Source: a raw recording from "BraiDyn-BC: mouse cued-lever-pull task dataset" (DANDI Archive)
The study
25 water-restricted, head-fixed mice were trained over 15 sessions to pull a lever with the right forelimb within 1 s of a tone and hold it for a water drop, during imaging of the whole dorsal cortex. The collection was made to relate cortex-wide activity to movement and to behavioural change during learning.

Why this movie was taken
It is one excerpt of many, not chosen for its content: training day 11, awake male VG1-GC#117 (VGluT1-Cre::Ai162), GCaMP6s in excitatory neurons, through intact skull. Olfactory bulbs are at top, visual cortex at bottom, left hemisphere on the left. Left panel: blue-excited fluorescence, fixed contrast. Right panel: blue minus violet dF/F against each pixel's 25th percentile, -5.5% (black) to +26.4% (white); brighter means more active. It shows population signal, not single cells; some blood-flow signal remains on vessels. Clip 0-59.4 s, 199 frames of 9 averaged raw frames (about 0.3 s each), so faster events blur. No scale. Tones (0.2 s): 3.8, 31.8, 41.5, 55.8 s (successful pull); 50.5 s (pull too short); 9.9, 16.7 s (missed). Water: 4.5, 32.1, 42.2, 56.3 s. Pulls and licks also occur outside trials, e.g. near 12.4, 19, 22.8, 27.5, 37.6, 46.6 s.

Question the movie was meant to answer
Does activity across dorsal cortex change around tones, pulls, licks and water, and where and when?

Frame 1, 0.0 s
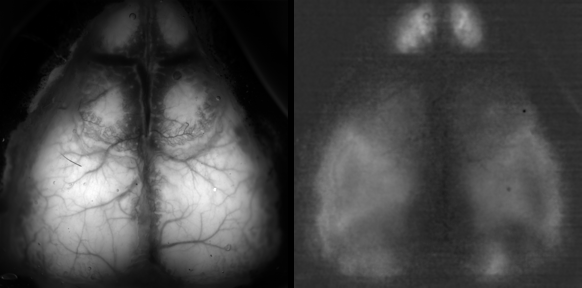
Excitatory neurons across the dorsal cortex report their activity here through GCaMP6s, which brightens when spiking and synaptic input raise intracellular calcium. Because the sensor decays slowly and each frame spans about 0.3 s, every area shows a smoothed population signal, with dendrites and axons contributing alongside cell bodies. From front to back lie the olfactory bulbs, the frontal motor areas, the somatosensory cortex out to the sides, the retrosplenial cortex along the midline and the visual cortex. In other work, these areas exchange signals through thalamic, corticocortical and callosal connections, and movement and arousal engage many of them together. A right-forelimb pull should draw especially on left motor and forelimb somatosensory cortex, while licking and tongue contact engage orofacial areas on both sides. The experiment asks how tone, pull and water shape that pattern in a trained animal.

At this moment, 3.8 s before the first tone, the cortex is outside a trial but not outside behaviour, because the lever record shows an unprompted pull beginning at 0.1 s. Both bulbs are well above baseline at about 10%, probably driven by sniffing or odour input to mitral and tufted cells. Lateral, largely somatosensory cortex is moderately active on both sides, more on the left, and a small posterior patch, probably visual, is active on the right. Frontal cortex is weaker, and midline retrosplenial cortex is quiet. One frame cannot show whether this activity is rising or fading.

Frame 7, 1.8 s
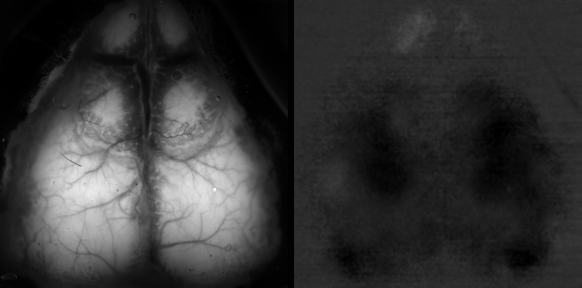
The dorsal cortex winds down after the unprompted pull of 0.1-0.4 s, and it does so region by region. Frontal areas fall first, reaching about baseline by 0.3-0.6 s, while somatosensory cortex stays active on both sides, more on the left, as right-forelimb feedback would predict. By 1.2 s the medial, probably limb and trunk, somatosensory cortex has faded, while a lateral, probably whisker-related, area on the left stays active and a left frontal motor patch briefly brightens until 1.5 s. By 1.8 s somatosensory and posterolateral cortex lie below their baseline level in both hemispheres. This symmetry suggests that shared thalamic, callosal or arousal-related drive has fallen as the animal became still, though residual blood-volume signal could deepen the dip.

The bulbs follow later: they peak near 0.6 s, begin to fall by 0.9 s and have lost most of their signal by 1.2 s. The end of a sniffing bout could explain this, but so steep a fall is quick for GCaMP6s, so imperfect correction may contribute.

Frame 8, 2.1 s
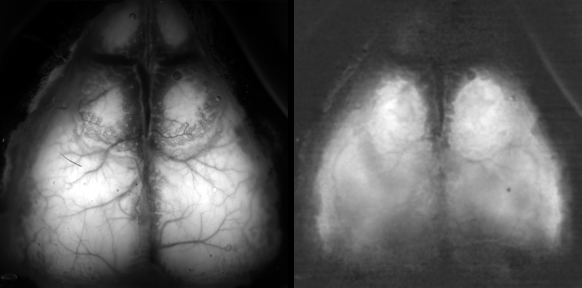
Excitatory neurons across most of the dorsal cortex activate together within about one 0.3 s frame, reversing the dip without any tone, pull or lick. Both frontal motor areas rise most, from just below baseline to about 21% dF/F. Lateral, probably whisker and orofacial, cortex follows at about 17% and medial somatosensory cortex at about 16%, while posterior visual cortex reaches only 2-5%. The bulbs do not join in, so a global illumination change is unlikely; the raw cortical fluorescence also rises.

Such symmetry argues against a right-forelimb command, and the load sensor reads close to its lowest level over these seconds, so a whole-body movement is unlikely too. Whisking or another facial movement would escape both records, and callosal coupling or shared thalamic and arousal drive could still recruit the two hemispheres from within. Alternatively, so steep and widespread a rise could be a brief hypersynchronous, interictal-like discharge: in other GCaMP6 transgenic mice such events favour frontal, motor and somatosensory cortex, are nearly always bilateral and have no obvious behavioural sign [PMC5604087]. How quickly it decays, and whether similar bursts recur apart from behaviour, should help separate these.

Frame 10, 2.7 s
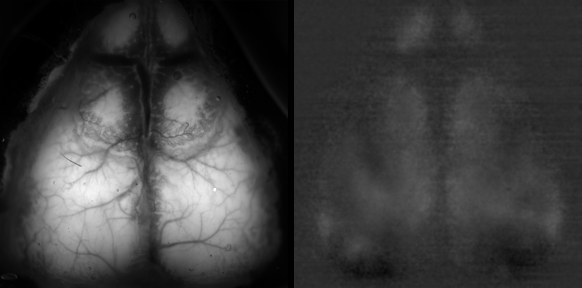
The cortical burst ends almost as abruptly as it began: frontal motor areas lose about half their signal by 2.4 s and sit only slightly above baseline by 2.7 s, still before the tone. In other GCaMP6s mice, calcium transients take about 0.4-0.65 s to halve [PMC4177405], so a fall by half in one frame lies at the fast end of what the sensor allows and implies that the synchronous drive was very brief. Blood-volume absorption or imperfect correction may have sharpened it a little. A single short volley in a still animal fits a hypersynchronous discharge better than sustained movement, though a facial twitch or whisk remains possible. Faint off-brain edges that brightened at 2.1 s have also faded, probably because they carried scattered cortical light.

Recovery is uneven. Retrosplenial and medial parietal cortex and the lateral posterior rims keep weak activity, while posterior, probably visual, patches fall to or below baseline, more on the right, through reduced firing or residual blood signal. The bulbs regain only a little signal as the cortex quiets, again following a separate course.

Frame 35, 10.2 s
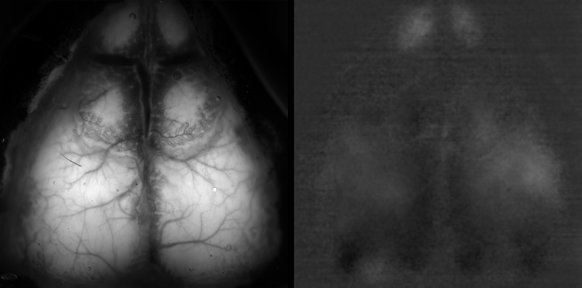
The cortex sinks into a deep low after the burst, and broad activation then follows the pull of the rewarded trial. At 3.3-3.6 s somatosensory and lateral cortex sit at the floor of the dF/F range on both sides, while retrosplenial cortex is raised to about 5% at 3.3 s, so the low is not global. A synchronous pause after the burst could cause it, deepened by delayed blood absorption. It is lifting at the tone.

Activity climbs clearly from 4.5 s, as the pull, first lick and water arrive within about 0.1 s of each other, so these cannot be separated. By 5.1 s nearly all dorsal cortex and both bulbs are active. Medial somatosensory cortex peaks near 20% at 5.4 s with posterolateral visual areas next, unlike the frontal-dominated burst at 2.1 s, and the bulbs peak at 5.7 s. Movement, licking, sniffing and arousal probably act together.

At 6.6 s lateral, perhaps whisker or orofacial, patches persist while visual cortex is low. Visual cortex is then strongly active on both sides at 7.5-8.4 s, with no pull or lick and little body movement, so spontaneous or arousal-related drive is likely. It has mostly faded by 9.0 s.

At 10.2 s, 0.3 s into the missed trial, right somatosensory cortex is moderately active, but it had been rising since 9.3 s, and no cortex-wide response has appeared.

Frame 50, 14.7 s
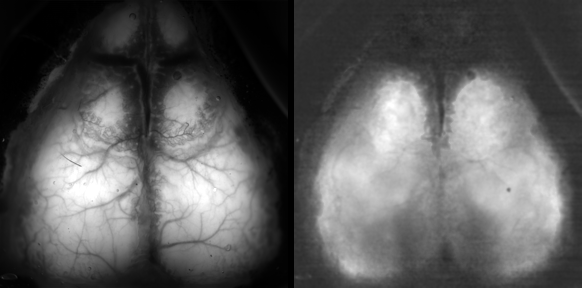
The missed tone is followed by quiet cortex, then broad activation comes with a self-initiated pull and lick. By 10.8-11.7 s frontal, medial and lateral areas sit near or below baseline, with weak posterolateral activity, so in this trial the tone alone evokes no visible sustained cortex-wide response. At 12.0 s, about 0.4 s before the pull, posterolateral and medial, including retrosplenial, cortex rise to about 6-7% while frontal and somatosensory areas stay low; this could be preparation or rising arousal. By 12.6 s both hemispheres activate. The bright midline sinus and its veins are probably residual blood or motion signal rather than neurons.

Activity then concentrates in medial, probably limb and trunk, somatosensory cortex at 13.2 s, somewhat more on the left, as right-forelimb feedback would predict. The bulbs peak at 13.5 s, about 1 s after the pull, probably with sniffing. By 13.8 s posterolateral, probably visual, cortex is intensely active, about twice as strongly on the left.

At 14.4-14.7 s frontal, lateral and medial somatosensory cortex surge to 18-21% while the bulbs return to baseline, without a pull or lick and with little body movement recorded. This resembles the 2.1 s burst, though it builds over two frames and no low precedes it. Hypersynchrony and a facial movement both remain possible.

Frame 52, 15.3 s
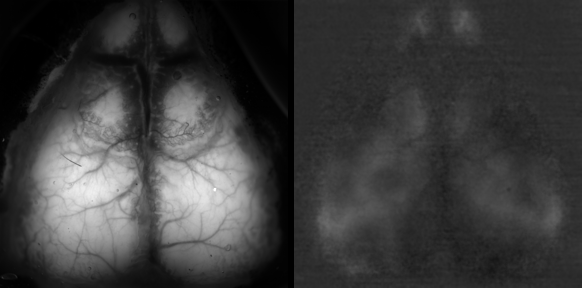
The second cortex-wide burst collapses at least as fast as the first, so this looks like a stereotyped, self-terminating event. Frontal motor areas fall from near the top of the dF/F range to less than half by 15.0 s, and to about baseline by 15.3 s, 1.4 s before the next tone. Such rapid loss implies that excitatory drive stopped almost at once, probably through recruited inhibition or a shared pause in input. Because GCaMP6s usually takes longer to halve [PMC4177405], blood absorption or the violet correction may steepen the fall. Recurrence without a pull, a lick or much body movement favours a hypersynchronous discharge or other internally generated volley, although a small facial twitch would leave no trace in these records.

Weak activity survives in bilateral posterolateral patches, probably at the whisker-visual border, in somatosensory cortex around a dimmer left core, and along medial frontal cortex, more on the left. These areas may be receiving separate, continuing input. The bulbs rise only slightly, to 2-3%, far less than after the recent pull, so the burst does not bring the strong bulb response that accompanied behaviour.

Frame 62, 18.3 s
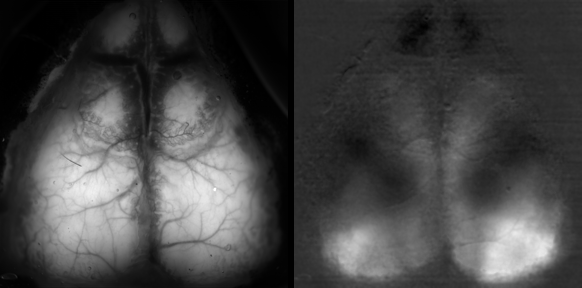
Cortical excitatory neurons swing from a deep low into a third frontal-led burst, and activity then moves to visual cortex. At 15.9-16.2 s frontal and somatosensory areas lie well below baseline on both sides while posterolateral cortex stays active, more on the right. At 16.8 s, about 0.1 s after the tone, both frontal motor areas and lateral cortex surge while the most posterior cortex stays low. The tone may have triggered this, but the earlier tones showed no such immediate burst and two similar bursts had no tone, so coincidence is possible. A whole-body startle is unlikely, since the load sensor barely registers movement. The preceding low, also seen before 2.1 s, suggests rebound from a synchronous pause, although the 14.7 s burst had no such low.

By 17.4 s most of the burst has gone, leaving anterolateral frontal patches, perhaps orofacial motor cortex, through 17.7 s. Visual cortex is intensely active by 18.3 s, more on the right, before the next pull or lick; spontaneous or arousal-related drive is plausible. The bulbs fall below baseline, so cortical bursts do not in themselves raise them.

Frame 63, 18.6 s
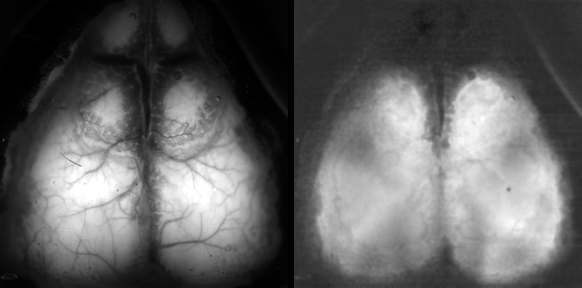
Excitatory neurons across both hemispheres fire a fourth burst, rising within one 0.3 s frame and only 1.8 s after the third. It is the most widespread so far: both frontal motor areas go from slightly above baseline to over 20%, slightly stronger on the right, somatosensory cortex climbs from about baseline to about 18%, and medial, including retrosplenial, cortex reaches 16-18%, about twice its level in the earlier bursts. The bulbs stay near or slightly below baseline, again outside the event.

No tone coincides, so a tone is not needed for this pattern. The lick sensor and lever register contact at 18.9-19.0 s, only 0.3-0.4 s later, so preparation or the start of movement could contribute, and retrosplenial recruitment may belong to that. The near-symmetry does not suit a purely right-forelimb command. Frontal cortex was not low beforehand, so a rebound from a frontal pause is not required, although somatosensory cortex did dip first.

Visual cortex loses only about a fifth to a quarter of its preceding peak and stays clearly active, so the burst spreads over a cortex already driven from behind. The small fall could be fading visual drive or sensor decay and does not require active inhibition.

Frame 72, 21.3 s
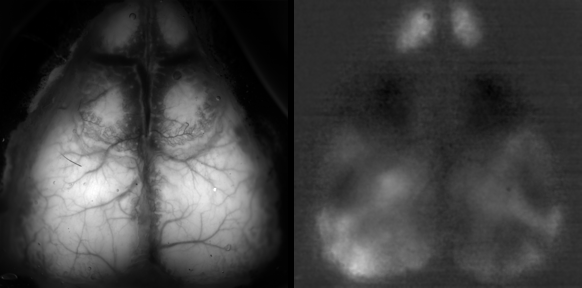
The fourth burst passes into sustained somatosensory activity around the pull or lick near 19 s, so this episode is not purely a brief discharge. Frontal motor cortex loses much of its signal by 19.2 s but is still clearly active, whereas it had returned to about baseline 0.6 s after the first two bursts; continuing movement-related input probably holds it up. Medial, probably limb and trunk, somatosensory cortex strengthens on both sides through 19.8 s. The similar focus at 13.2 s also followed behaviour, which supports sensory feedback from posture and limbs. Its near-symmetry suggests whole-body adjustment beyond the right forelimb.

Frontal activity withdraws toward the midline by 20.4 s, then lies well below baseline by 21.3 s, through reduced firing or delayed blood absorption. A somatosensory focus persists more on the left. The bulbs rise from 19.2 s and peak near 20.4 s, possibly with sniffing. Left posterolateral, probably visual, cortex flares separately by 21.0 s and is already weakening, without a listed event.

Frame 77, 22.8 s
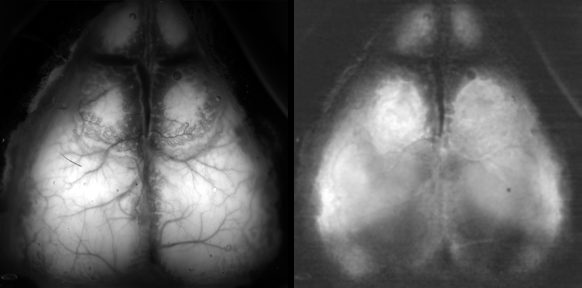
Excitatory neurons across both hemispheres go from a low state into a fifth frontal- and lateral-led activation, this time around the pull that starts near 22.7 s and the lick at 22.8 s. Beforehand the frontal dip recovers toward baseline by 22.2 s, while the left somatosensory focus fades and medial cortex, including probably retrosplenial, drops below baseline. Only posterolateral, probably visual, patches stay active, mainly on the left.

Frontal motor and lateral, probably whisker and orofacial, cortex surge by 22.5 s and are still climbing at 22.8 s, when medial somatosensory cortex has also reached about 16% on both sides. The burst at 14.7 s built over two frames too, so the rise alone does not mark this one as different; its tie to a pull and to strong body movement does, and makes motor preparation and drive the likelier cause. Left frontal and lateral cortex are the stronger side, as a right-forelimb pull would predict, though licking and whisking could explain the bilateral spread. Visual cortex stays comparatively low, and the bulbs weaken modestly. Vessel and off-brain edges brighten too, so slight motion or scattered light may add some signal.

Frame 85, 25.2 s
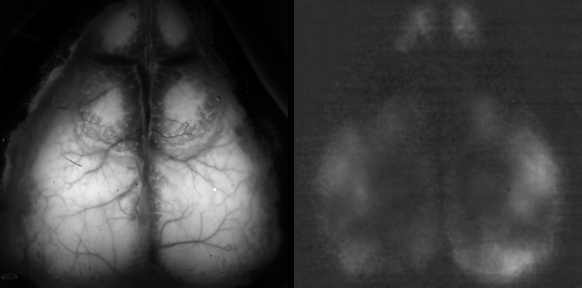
The activation around the 22.7-23.3 s pull winds down from front to back. Frontal motor cortex fades over about 1 s, with the left side losing most of its lead by 23.1 s and both sides near baseline by 24.0 s. This is slower than the collapse of the first two bursts, as expected if movement-related drive tapers off. Medial, probably limb and trunk, somatosensory cortex outlasts it as paired foci, still about 10% at 24.6 s. The same focus followed behaviour near 12.4 and 19 s, so sensory feedback is more likely, though near-equal sides again suggest whole-body adjustment, and the load sensor does record movement. A second, very brief lever deflection at 24.3 s brings no new frontal rise, so it may be part of the release or a posture shift, and it may help hold the somatosensory foci up.

Posterolateral, probably visual, cortex strengthens to about 15% on both sides by 24.3 s, then persists mainly on the right. Lateral, probably whisker, cortex does the reverse of the medial foci: its core dims by 24.0 s, then regains activity by 24.9-25.2 s, more on the right, as the foci vanish. Whisking could drive this return, or inhibition may have lifted. The bulbs rise as frontal cortex falls, peak at 24.6 s and fade by 25.2 s, perhaps marking a sniffing bout.

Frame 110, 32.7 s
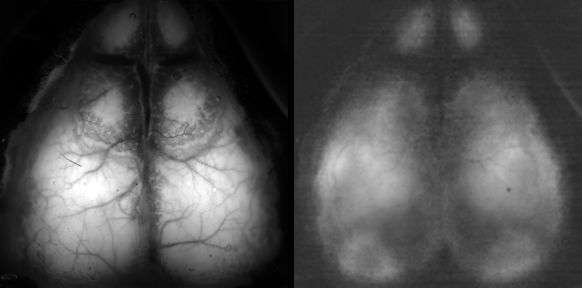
The cortex moves from a visual surge and an unprompted pull, through a quiet spell, into a somatosensory-led response in the second rewarded trial. At 27.3 s visual cortex jumps on both sides from about 2% to about 25%, the strongest visual activity so far, and retrosplenial cortex rises to about 10%, just before the pull and lick at 27.5 s. No frontal burst follows: at 27.6 s both hemispheres are active but frontal cortex reaches only about 7%. The surge could be arousal or preparation ahead of the action, or spontaneous. The bright midline sinus again suggests some motion or blood signal. Medial somatosensory cortex peaks at about 11% at 28.2 s and the bulbs at 28.5 s. By 28.8 s frontal cortex is slightly below baseline, more on the right, through reduced firing or delayed blood absorption, while left visual cortex and the bulbs stay active.

Near the tone at 31.8 s most areas are still near baseline. Somatosensory cortex rises at 32.1 s, with the pull at 32.0 s and water at 32.1 s, and by 32.7 s limb, trunk and lateral somatosensory cortex dominates, slightly more on the left, while midline retrosplenial cortex remains weak. The similar pattern 0.6 s after water in the first trial suggests a repeatable response, probably combining right-forelimb feedback, licking and arousal. The bulbs have risen too, consistent with sniffing. The tone alone produced no immediate rise; pull and water remain too close to separate.

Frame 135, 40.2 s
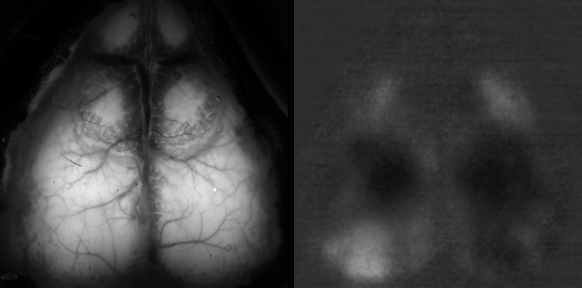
The rewarded response turns from somatosensory-led into another brief frontal burst, then gives way to a low and a further behaviour-linked cycle. Somatosensory cortex peaks near 33.0 s and the bulbs near 33.3 s. At 33.9 s, 1.8 s after water, both frontal motor areas and lateral, probably whisker and orofacial, cortex leap to about 17-24%, more on the right, while medial somatosensory cortex stays near 9%. The frontal signal is more than halved by 34.2 s and near baseline by 34.5 s, as brief as the bursts at 2.1 and 14.7 s. This one coincides with a momentary lever deflection at 33.8 s, so a twitch or short movement may be its cause or its consequence. The lick sensor has registered nothing since 32.5 s, so licking is an unlikely driver. By 34.8-35.1 s the same areas lie at or below baseline, through reduced firing or delayed blood absorption, and frontal patches then regain moderate activity at 35.4-36.6 s with no pull or lick.

The pull at 37.5-38.0 s brings widespread activity at 37.8 s, with the bright sinus again suggesting motion or blood signal. Somatosensory cortex peaks at about 13% on both sides at 38.1-38.4 s and the bulbs at 38.7 s, about 1.2 s after the pull began, which again fits limb feedback and sniffing. By 40.2 s, 1.3 s before the tone, somatosensory cores have fallen below baseline, while anterolateral frontal patches, stronger on the right, and left visual cortex are active, the latter since a surge at 39.9 s without a listed event.

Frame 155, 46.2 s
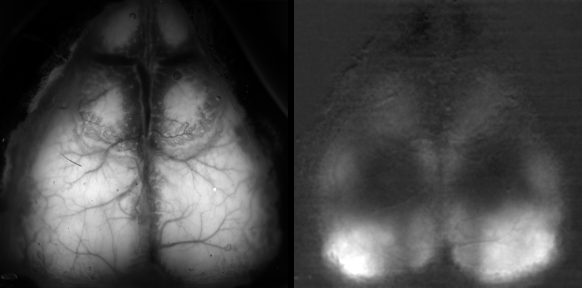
Excitatory neurons repeat the somatosensory-led response in the third rewarded trial, from a low state at 41.1 s. By 42.3 s, about 0.1 s after water, both hemispheres are already active, so the tone, pull or licking probably began the rise before water; the bright midline sinus suggests some motion or blood signal. At 43.2 s somatosensory, lateral and posterolateral visual cortex and the bulbs are strongly active while midline retrosplenial cortex stays weak, as in the earlier rewarded trials.

By 44.1 s only lateral patches, medial frontal foci and the bulbs remain modestly active. The strong frontal activity seen 1.8 s after water in the previous trial is absent at 1.9 s here, so it is not a fixed reward response. Somatosensory cortex then falls far below baseline on both sides at 45.3 s, through reduced firing, delayed blood absorption or both.

Visual cortex becomes intensely active bilaterally by 46.2 s, just before the behaviour listed near 46.6 s. A similar peak preceded the 19 s behaviour, so rising arousal is plausible, but spontaneous activity remains possible.

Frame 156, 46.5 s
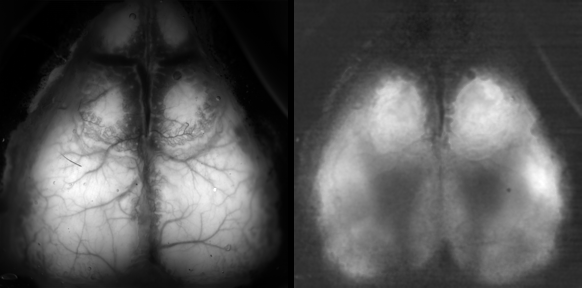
Frontal motor and lateral cortex fire together in another frontal-led burst, rising within one 0.3 s frame as the lever pull begins at 46.5 s and before the first lick at 46.7 s. Both frontal areas climb from slightly above baseline to 18-21%, and lateral, probably whisker or orofacial, cortex is strongest on the right. Medial somatosensory cores rise from about zero to only 6-7%, far behind their surroundings, so limb feedback is probably only starting. The bulbs again stay out.

Visual cortex falls at the same moment from its intense peak to less than half. A visual peak also came just before the 18.6 s burst, although there it faded far less, and the larger visual surge at 27.3 s led to a pull without a frontal burst. A visual peak may therefore mark a state from which action sometimes arises, not a step toward bursting. Competing inhibition could explain the drop, though it is fast for GCaMP6s and blood signal or correction may steepen it. Motor drive, whisking or preparation could produce the burst, while its bilateral, slightly right-leaning form does not suit a purely right-forelimb command; hypersynchrony remains possible. Faint off-brain edges brighten too, suggesting scattered light or slight motion.

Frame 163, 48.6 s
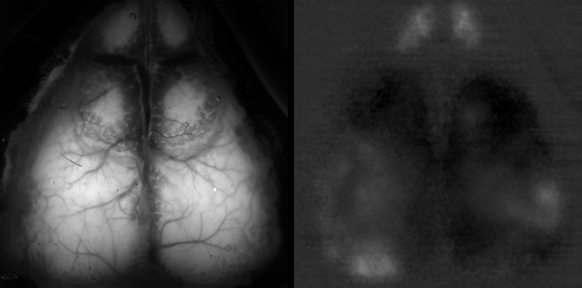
The burst becomes a movement-linked sequence running from frontal motor to somatosensory cortex. Frontal and lateral cortex peak at 46.8 s, during the pull, with the left frontal area nearly catching up with the right. Medial, probably limb and trunk, somatosensory cortex, already climbing on both sides at 46.5-46.8 s, rises progressively to about 18% at 47.4 s as frontal signal halves, with the left pulling ahead from 47.1 s. This delay of about 0.6 s between peaks fits motor drive followed by feedback from the limbs, and the left lead suits right-forelimb use, although the right side follows closely. Such an orderly, sustained sequence makes an isolated hypersynchronous discharge less likely here.

The bulbs, silent at 46.5 s, rise from 46.8 s and are strongest near 48.0-48.3 s, about 1.5 s after the pull began, probably with sniffing.

Frontal cortex reaches baseline by about 48.3 s and lies below it on both sides by 48.6 s, about 1.8 s after its peak. That lag suits delayed blood-volume absorption left by imperfect correction, though reduced firing may add to it. Left visual and right lateral patches stay active, so the low is not cortex-wide.

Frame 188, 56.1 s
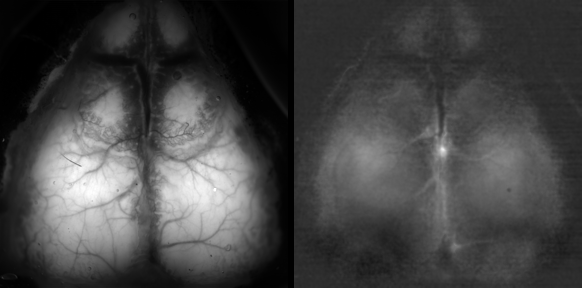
The unrewarded trial produces the same broad pattern as the rewarded ones, so water is not required for it. From a mostly low cortex at 49.8 s, lateral areas rise to about 6% and somatosensory areas to about 3% by 51.0 s, 0.5 s after the tone and before the pull, perhaps through anticipation or whisking, although lateral cortex was already rising at 50.4 s. The main response waits for the too-short pull and licks at 51.5-51.9 s: somatosensory cortex jumps from about 3 to 11% at 51.6 s, and by 52.2 s somatosensory, lateral and visual cortex are at about 15% with the bulbs rising, while midline retrosplenial cortex stays weak. Limb feedback, licking for an expected reward, arousal and sniffing could drive this.

Visual cortex then surges separately at 53.4 s, to about 25% on the left and half that on the right, after the pull and licks have ended; it fades over the next two frames as medial frontal patches appear and the left somatosensory core dips. By 54.3-54.9 s posterolateral cortex is below baseline, with medial, probably retrosplenial, cortex slightly raised, as before the first tone.

At 55.8 s, at the tone, the cortex is still near baseline. At 56.1 s, around the start of the pull and licks at 56.2 s, somatosensory cortex is already active on both sides. Pull-related drive probably starts this rise, though the tone may add to it; the bright sinus and veins again suggest motion or blood signal.

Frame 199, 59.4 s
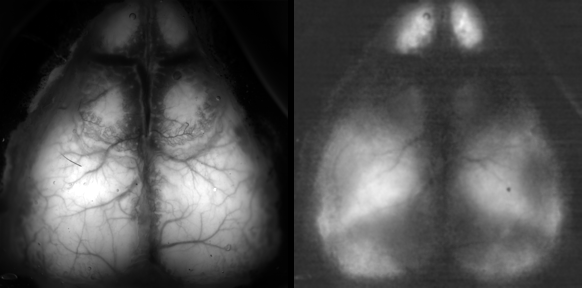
Somatosensory cortex carries the fourth rewarded response, and continuing input sustains it well beyond what slow GCaMP6s decay would explain. By 56.7 s, 0.4 s after water, limb and lateral areas are active on both sides. The lever moves again at 56.8-57.0 s, and frontal motor cortex then joins modestly, peaking at 8-10% at 57.0-57.3 s and fading by 58.2 s, while the medial, probably limb and trunk, focus builds to the top of the dF/F range at 57.6-58.2 s, stronger on the left. That bias and delay fit right-forelimb feedback, with posture probably recruiting the right side.

Activity then spreads back and outward into a diagonal, perhaps trunk and whisker, band, with visual patches strengthening. At 59.4 s, 3.1 s after water, it remains strong, whereas somatosensory cortex was far below baseline at that delay in the third trial. Body movement is the likely reason: the load sensor reads more than twice the session average, its highest in the clip, whereas the third trial had gone still by then. Licking cannot sustain it, since the last contact is at 56.9 s. The bulbs surge by 57.3 s and stay high, consistent with sniffing, while retrosplenial cortex stays weak. The bright sinus signal is mostly gone by 56.7 s, favouring brief motion at the pull.

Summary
Excitatory neurons of the dorsal cortex, linked by thalamic, callosal and arousal pathways, moved through a few recurring, mostly bilateral states. The most regular was tied to action: after each of the eleven main lever pulls, medial, probably limb and trunk, somatosensory cortex rose and usually peaked within about 1 s, and the bulbs peaked 1.0-1.9 s after pull onset. Frontal-led bursts were the second state. Those at 2.1, 14.7, 16.8 and 33.9 s lost half or more of their signal within about 0.3 s; the first three came without a pull or lick and with almost no body movement. Around the pulls near 19, 22.7 and 46.5 s, frontal-led activation lasted longer and passed to somatosensory cortex. The clearest case ran from a frontal peak at 46.8 s to a somatosensory peak at 47.4 s, consistent with motor drive followed by limb feedback.

Visual cortex surged separately (7.8, 13.8, 18.3, 27.3, 46.2, 53.4 s). Deep lows followed some activations, including the first burst (3.3-3.6 s) and several frontal peaks (21.3, 34.8, 48.6 s), through reduced firing or delayed blood absorption.

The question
Largely yes for pulls, only partly for the rest. Somatosensory and lateral cortex rise on both sides with the pull, and frontal motor cortex joins variably. The left is often slightly stronger, as right-forelimb use predicts. Water is not required: pulls without water (12.4, 27.5, 37.5, 51.5 s) gave the same pattern, averaging about 14% in somatosensory cortex against about 17% with water. The response lasted longest after 56.2 s, when body movement was highest. Licks nearly always accompanied pulls, so the two cannot be separated. Tones by themselves did little: six of seven brought no immediate cortex-wide burst. The exception, the missed tone at 16.7 s, may be coincidence. Across six clips from four mice, frontal surges fell on four of 40 tones, against about one expected by chance, and one of those came just before a pull, so an occasional tone-triggered burst is possible. Bursts and visual surges without any listed event show that cortex-wide change is not specific to the task.

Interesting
1. Brief frontal-led bursts recur without recorded movement. They could be hypersynchronous discharges: in other GCaMP6 mice such events favour frontal, motor and somatosensory cortex, are nearly always bilateral and lack obvious behaviour [PMC5604087], though they were rare with VGluT1-Cre drivers and that study did not include this reporter. Normal internal volleys, or facial twitches and whisking that the sensors miss, remain possible. Similar brief bursts appear in two other mice of this line and once in this mouse on day 6. I am confident that they recur but unsure of the cause. Full-rate imaging with face video and local field potentials would decide, with a different GCaMP line as a control.

2. Visual surges preceded pulls by 0.2-0.7 s in three of six cases (18.3, 27.3, 46.2 s). This could mark arousal before action, but the other three had no such sequel, and a mouse that never pulled the lever in its clip had many similar surges, so they do not depend on pulling. Confidence in an arousal link is low. Many sessions aligned to visual surges, with pupil and movement tracking, would test it.

3. The bulbs follow pulls and not cortical bursts: they reached 7-14% after every main pull but 5% or less after the three bursts without pulls. The same lag of about 1.2 s appears in this mouse on days 1 and 6. Confidence in the link is fairly high; sniffing as the cause is a guess. Respiration recording, with nasal airflow or odour manipulated, would test it.

